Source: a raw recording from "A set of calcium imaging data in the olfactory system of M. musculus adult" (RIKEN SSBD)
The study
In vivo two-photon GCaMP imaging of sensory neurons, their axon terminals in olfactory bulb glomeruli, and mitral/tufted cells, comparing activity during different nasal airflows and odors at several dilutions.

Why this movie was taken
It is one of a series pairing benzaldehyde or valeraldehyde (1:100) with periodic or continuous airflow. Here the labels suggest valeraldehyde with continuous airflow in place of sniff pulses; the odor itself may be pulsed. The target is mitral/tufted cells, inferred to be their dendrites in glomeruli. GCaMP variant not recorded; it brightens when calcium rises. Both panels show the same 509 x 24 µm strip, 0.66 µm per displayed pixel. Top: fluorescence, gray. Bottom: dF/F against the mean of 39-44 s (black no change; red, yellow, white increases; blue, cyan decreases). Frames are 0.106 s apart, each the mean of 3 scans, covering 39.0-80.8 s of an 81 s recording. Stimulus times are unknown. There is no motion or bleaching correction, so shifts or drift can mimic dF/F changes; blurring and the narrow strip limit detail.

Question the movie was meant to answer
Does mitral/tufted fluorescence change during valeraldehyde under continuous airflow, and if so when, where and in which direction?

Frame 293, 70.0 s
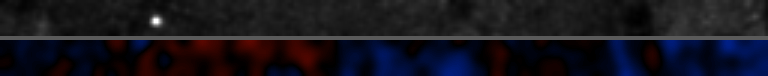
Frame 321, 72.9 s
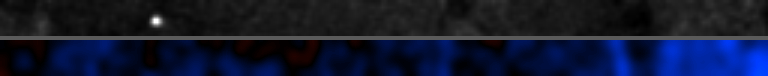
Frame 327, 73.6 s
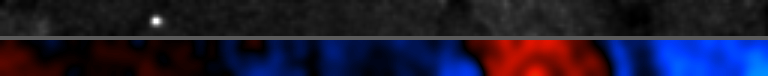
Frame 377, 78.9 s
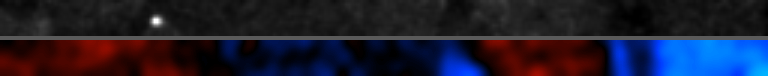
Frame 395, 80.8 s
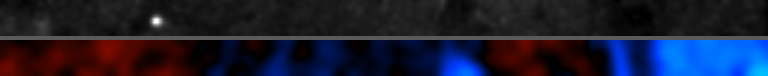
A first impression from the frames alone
Probable loss of steady air silences one mitral/tufted channel and switches others on. Seen: without any odor volley, neuropil beyond the widest gap falls smoothly from about 72.7 s to a stable floor. The channel between the gaps rises from about 73.1 s and wanes over several seconds, and neuropil around the bright body rises and holds. The boundaries are sharp, and the bright body barely moves. Notes: the fall recurs at the same delay in companion recordings. Inference: steady airflow supports tonic output in some glomeruli and holds others down, so air offset is encoded with opposite signs in neighbouring channels. Release from inhibition fits the half-second lag but is not shown.

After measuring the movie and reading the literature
Stopping nasal air dims and brightens neighbouring glomeruli
When airflow through the nose apparently stops, about 12 s after odor pulses end, one patch of mouse olfactory bulb output tissue dims by a third to a half in all six recordings, while neighbouring patches brighten promptly only in the three recordings made with valeraldehyde.

Airflow through the nose can keep parts of the olfactory bulb active without odor. This movie appears to capture the air stopping. No airflow record, odor-free trial, reference dye or inhibition block is available, so cause and mechanism are not directly tested.

The reported changes are real. From about 72.8 s, neuropil beyond the widest gap falls to roughly 40% of baseline. The patch between the gaps peaks 62% up and averages 24% up; tissue left of the bright body ends about 35% up; a stretch between is unchanged. Steps far exceed pre-odor placebo steps, and all six sub-blocks of each zone agree. Motion proxies predict almost none of the change, although they explain little variance. The averaging and blur cannot make seven-second steps of opposite sign. A small focus shift is unlikely but not excluded. In 2 of 3 valeraldehyde movies the middle patch first dips, then rises; in the third the dip is within sniff troughs.

The air stop is well supported. In 2 of 2 periodic movies, sniff-locked modulation of the far zone falls from about 9-12% to about 0.5% at that time. The far fall occurs in 6 of 6 movies, 18.1-18.6 s after odor onset. For the four continuous movies, air-off is inferred from this match. Steady and pulsed air behave alike, so loss of any airflow is the relevant change.

The opposite-sign code is not general. The middle patch rises just after the far fall in 3 of 6 trials, all valeraldehyde, with nearly identical step maps. After benzaldehyde it rises too early in two trials, from about 70.9 and 72.5 s, and falls strongly in one. These results partly meet the reader's own refutation test. They might reflect odor history, but benzaldehyde files all precede valeraldehyde files, so session drift is an equal candidate. The far and middle zones are positively correlated before odor in 6 of 6 movies, and far silence did not raise the middle patch in one trial, so simple release from the far zone is not supported. Rebound, wider disinhibition, and mechanical versus chemical drive remain untested.

The nearest paper I opened, Courtiol 2011, already shows mitral units that need nasal air to fire; clean-air suppression of some output cells is also known. What is left as new is modest: in one field, probably one animal, neighbouring patches end brighter when air stops, in some trials and not others. The probable source, Iwata 2017, was not accessible and may plot it.

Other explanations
1. Focus or brain shift as air pressure changes, about 4%. Against: sub-pixel bright-body shift, retained texture, unchanged mid zone in 6 of 6, step-map correlations 0.97-1.00 among 76, 77 and 78. For: channel texture correlation falls to 0.50-0.77 in five movies, and the motion proxies are weak (R2 0.02-0.18), so a pure axial shift is not formally excluded.

2. Odor aftermath rather than air. Rejected for the far fall by sniff-rhythm loss, directly in 2 of 2 periodic movies. For the channel and left rises, about 35%: benzaldehyde trials differ and the channel can rise before air-off.

3. Session drift rather than odor history. Benzaldehyde files are 72, 73, 75 and valeraldehyde 76-78, so odor is fully confounded with file order; about 40% as the cause of the difference between odor groups. Cannot be separated here.

4. Air carries ambient or residual odor, making the drive chemical rather than mechanical; about 30%. Untested.

5. Switching transient. Left briefly rises from about 0.45-0.49 to 0.71-0.78 at air-off in 2 of 2 benzaldehyde continuous movies, and the channel reaches 1.80-1.96. No such brief excitation in 77, where both zones dip. Minor there.

6. Rebound within the channel rather than release from inhibition by the far zone. Untested; a far fall without a channel rise in 75 shows far silence is not sufficient.

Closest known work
Nearest opened: PMC3027679 (Courtiol 2011). Same: nasal air ON versus OFF without odor changes mitral/tufted activity; 12 of 45 units were air-sensitive and 75% of those were silent without air; it cites continuous firing under continuous air. This already covers the far fall in kind. Left as new: neighbouring patches that end brighter after air stops (channel and left in 3 of 6 movies promptly), mapped in one field, and variation in sign between trials.

PMC13116878 (opened): airflow sustains glomerulus-specific basal activity; nostril plugging lowers it at the group level. Awake mice, mixed cell types, tens of minutes.

PMC6597857 (passages): clean-air inhalation suppresses 21 of 231 superficial tufted and 2 of 89 mitral cells, so air-suppressed output cells are known. No airflow stop or sustained rise was seen in the passages read.

PMC3166066 (passages): against a disinhibition expectation, blocking the olfactory nerve in rat caused neither increase nor decrease; it cites frog deafferentation increasing mitral activity.

PMC3432043, PMC5179112 (passages): respiratory patterning; no airflow-off map seen. Iwata 2017 not opened.

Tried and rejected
- Projection, averaging or excerpting: three-scan averaging limits timing to about 0.1 s, and the 4 um blur and my column averages soften edges, but neither can create opposite-sign steps lasting 7 s; all measures use the gray panel, not the dF/F display, and all six sub-blocks agree. The 39 s start hides air-on, and the recording ends at 81 s, so recovery cannot be seen.
- Global gain, laser or bleaching: rejected; mid step is 0.05 F0 or less in 6 of 6.
- In-plane motion: rejected; focus shift unlikely, not excluded.
- Far-channel push-pull before odor: not found; correlations 0.12-0.47, positive in 6 of 6. This counts against simple mutual inhibition.
- Smooth channel rise as a fixed offset response: rejected by 3 of 3 benzaldehyde movies.
- Joint dip as a general feature: narrowed to 2 of 3 valeraldehyde movies.
- Cross-movie absolute brightness: dropped; display scaling may differ.
- Curve-fit onsets: unstable (for example far 72.45 s in 77), so threshold and half-fall times are used.
- First spectral run crashed on an empty region; redone in a check. The left-edge region is off the frame in 75 and 73 and was not used there.
- Not runnable: logged airflow, odor-free air on/off, reference dye, GABA block.

